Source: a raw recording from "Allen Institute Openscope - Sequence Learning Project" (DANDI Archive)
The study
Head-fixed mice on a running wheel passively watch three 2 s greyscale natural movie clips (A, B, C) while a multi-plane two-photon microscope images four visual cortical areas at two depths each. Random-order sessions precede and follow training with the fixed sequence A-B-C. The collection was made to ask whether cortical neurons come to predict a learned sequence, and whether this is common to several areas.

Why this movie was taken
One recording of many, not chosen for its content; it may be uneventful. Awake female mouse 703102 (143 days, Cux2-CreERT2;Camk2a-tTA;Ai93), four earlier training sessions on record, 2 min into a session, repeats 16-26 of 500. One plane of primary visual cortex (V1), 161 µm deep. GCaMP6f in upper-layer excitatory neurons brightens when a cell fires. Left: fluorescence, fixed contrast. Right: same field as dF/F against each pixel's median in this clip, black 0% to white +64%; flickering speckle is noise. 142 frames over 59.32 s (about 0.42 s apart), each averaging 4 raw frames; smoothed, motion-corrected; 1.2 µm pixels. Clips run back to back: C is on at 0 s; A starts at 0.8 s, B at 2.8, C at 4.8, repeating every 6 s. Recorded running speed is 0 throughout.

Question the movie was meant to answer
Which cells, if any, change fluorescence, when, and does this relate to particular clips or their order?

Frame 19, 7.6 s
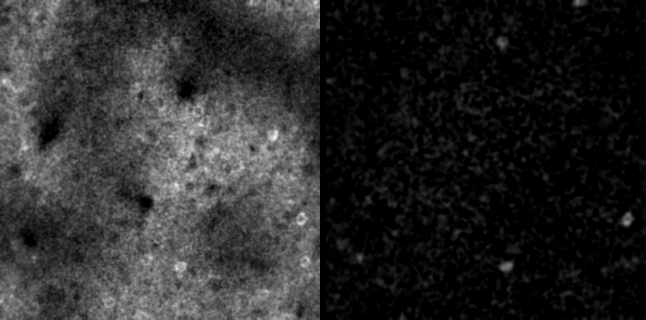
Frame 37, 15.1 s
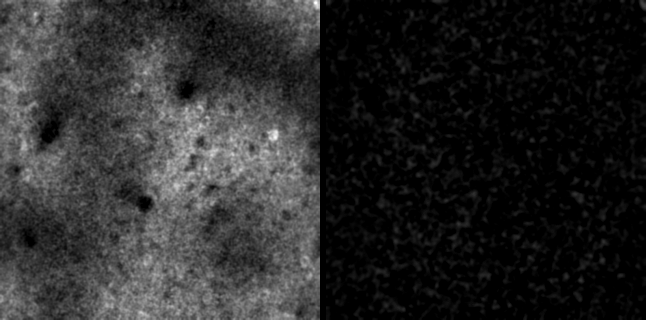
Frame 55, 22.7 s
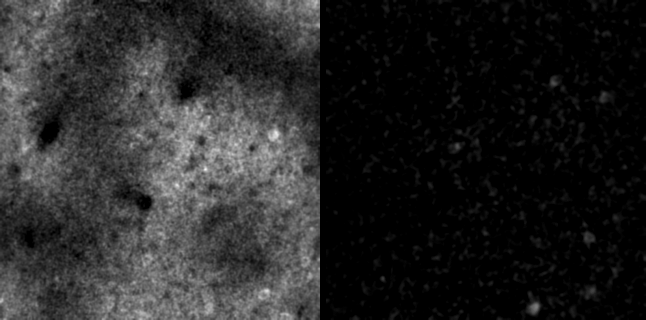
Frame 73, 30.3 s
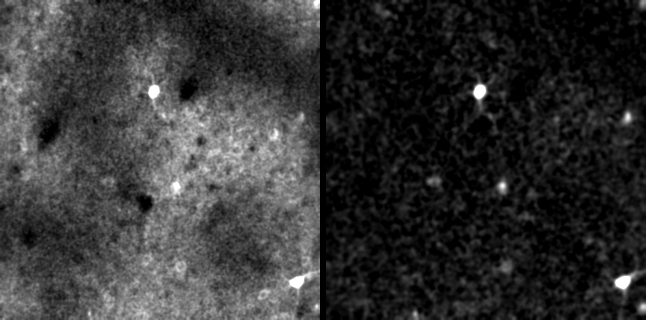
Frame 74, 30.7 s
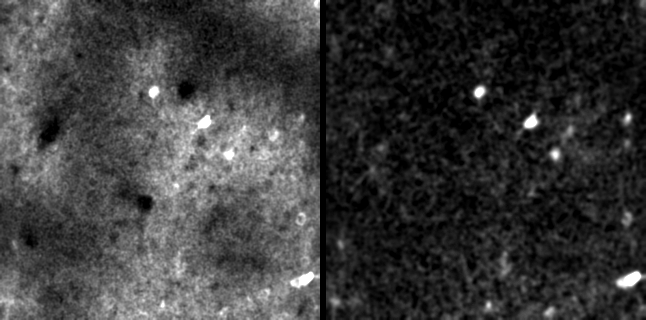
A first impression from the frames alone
The A cell may lose its early response to A and keep only a weaker, later one. Seen: in its strong As the cell fires in the first 0-0.5 s of A (0.8, 13.0, 18.9, 24.8-25.2, 31.1 s). After its very strong response at 31.1-31.6 s it misses the seventh A. When it is detectable again it is weak and late: 43.8 s (1.0 s into A), then 55.5-56.0 s (0.7-1.2 s into A, about 20%). The notes treat this as loss of gain, but the timing may have changed too. Inference: the cell may have two inputs, an early one tied to the switch or A's opening that dropped out, and a later one that survived. Intrinsic adaptation would scale both. Depression of one input, an eye shift, or loss of an expectation or onset signal would not. With images 0.42 s apart and very few weak responses, the delay is tentative.

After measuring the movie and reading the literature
The cell's late response was there before
One mouse visual-cortex cell can fire at two moments of the same film clip, just after it starts and about a second in; the later response was already present before the early one faded, so it did not appear as a replacement, but too few repeats are available to say whether the early one was lost selectively.

What cannot be settled comes first. Selective loss of the early response is not excluded (early share 0.66 to 0.34, p 0.09). Separate gains are not proven: shared gain with chance spiking fails at 5-10% dF/F per firing unit but not at 20-40%. Eye, pupil and full-rate data are absent, so cause and inputs are untested.

The first reader saw a layer 2/3 cell answer the start of clip A strongly, go silent after its biggest response, then return weak and late. Those frames are right. Two earlier repeats were missed, and they change the meaning. Repeat 2, before any loss, is late only: 6% at +0.35 s, then 23% and 30% at +0.77 and +1.19 s. Repeat 4 has two peaks, 25% at +0.13 s and 39% at +0.97 s. So the cell has two firing windows in A, and the late one did not appear as a replacement.

Against quiet-window noise, the ten repeats divide into early only (A1, A5), late only (A2, A10), both (A3, A4, A6) and neither (A7, A8, A9), with A8's late frame still above every quiet frame. Early responses are secure in 5 of 6 repeats before the fall and 0 of 4 after. I had read A9 as a weak early response; 3 of 78 quiet frames are as large, so it does not count.

Frame averaging does not explain the pattern. Repeats 2, 6 and 10 share a sampling phase; 2 and 6 differ, and 10 is 2 at about half size (r 0.96). Delays below 0.42 s cannot be measured, and clipped peaks hide the true size of the largest responses. Image correlation with active cells masked dips slightly at 30-34 s, so a brief small focus change may touch A6 and A7, but not A2 or A4.

Total response fell after A6 (p 0.029 with a free changepoint); the early part alone did not pass (p 0.17). A6 fell in a field-wide burst, and 3 of 6 selected A-active cells also fell below a quarter.

In the same field 14 and 9 days earlier the matched position had the late response in 12 of 17 As, including in random order, and an early one in 1 of 17. Running, depth and time in session differ, and identity is uncertain on one day.

No source paper was found. The nearest opened paper, PMC8397750, reports V1 movie responses as brief episodes, stable in time and variable in gain, which differ within one neuron across weeks. This single cell is a plausible within-minute case of that.

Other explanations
1. Early response selectively lost after A6, late one kept (first reader's core). For: secure early responses in 5 of 6 repeats before and 0 of 4 after; secure or probable late ones in 2 of 4 after. Against: A2 had no early response either; late also falls (25-30 to 10-12%); early share p 0.09, early drop p 0.17 with free changepoint. Probability 0.35.

2. One response with a drifting delay. Against: A4 shows two peaks with a dip; A2 is late between early A1 and A3. Probability 0.07.

3. Shared gain plus chance spiking or whole-cell adaptation. For: not rejected at 20-40% per firing unit; total drop p 0.029. Against: rejected at 5-10%. Probability 0.35 (overlaps a general fall).

4. Frame averaging or sampling created the difference. Against: A2 and A6 share a frame phase and differ; A2 and A10 share it and match. Delay finer than 0.42 s is untestable. Probability 0.03.

5. Axial shift. For: masked image correlation dips about 6 SD at 30-34 s and is slightly low to 41 s, the refuting case the reader named, so A6-A7 could be touched. Against: dip is small, largely recovered by A8-A10, ring in place; A2 precedes it. Sensitivity to shifts of a few um was not calibrated. Probability 0.08.

6. Eye position or arousal selects which window is driven. Other A cells also vary by repeat. No eye data; untested, about 0.4 as a cause of the variation.

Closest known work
Nearest: PMC8397750 (opened). Same: mouse V1 two-photon, repeated natural movies; a neuron usually has several brief episodes (mean about 0.6 s), stable in time and variable in gain, and episodes of one neuron vary differently. Differs: shown across weeks with averaged rates in 30 s clips. Left as new: one cell's two windows over 10 repeats within a minute, where separate variation is only suggested.

PMC10849505 (opened). Multi-day grating sequence, V1 L2/3; after training more cells peak at or near stimulus onset. Differs: population result, gratings, no within-minute loss.

PMC8397766 (opened). V1 movie responses drift across sessions; pupil size correlates with trial gain (r 0.31, movies). Differs: not split by episode.

PMC9512619 (opened). Fidgets in passive mice evoke broad V1 calcium events without changing visual responses. Relevant to the burst; no behaviour video here.

PMC8674536 (search listing only). Repetition-related rate decrease in macaque V1.

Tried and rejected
- A9 as proof of a surviving early response: withdrawn, 3 of 78 quiet frames reach its 9%.
- Separate gains as established: narrowed, since shared gain with chance spiking is not rejected at 20-40% per unit. Zero early-late correlation (rho -0.02, n=10) is too weak to show independence.
- Odd/even alternation: this cell's late share is higher in all even than in all odd repeats, noticed afterwards. Across 21 main-movie cells alternation is at chance (p 0.56), also in three other movies (two of them have 1 cell). Lag-2 population correlation is negative. Rejected as a general effect.
- Decay factor 0.15-0.45: A1's late part is decay-dependent (32, 18, 5; 'both' or 'early only'); A2 and A10 stay late only and A5 early only.
- ROI radius 4 vs 6 px: same pattern.
- Window edges: 0.7-1.3 s missed part of A3 (late 12 vs 36 with wider edges).
- Quiet ring brightness falls 2-5% after 36 s against 0.4-2% in the annulus; a small focus change or residual calcium cannot be told apart.

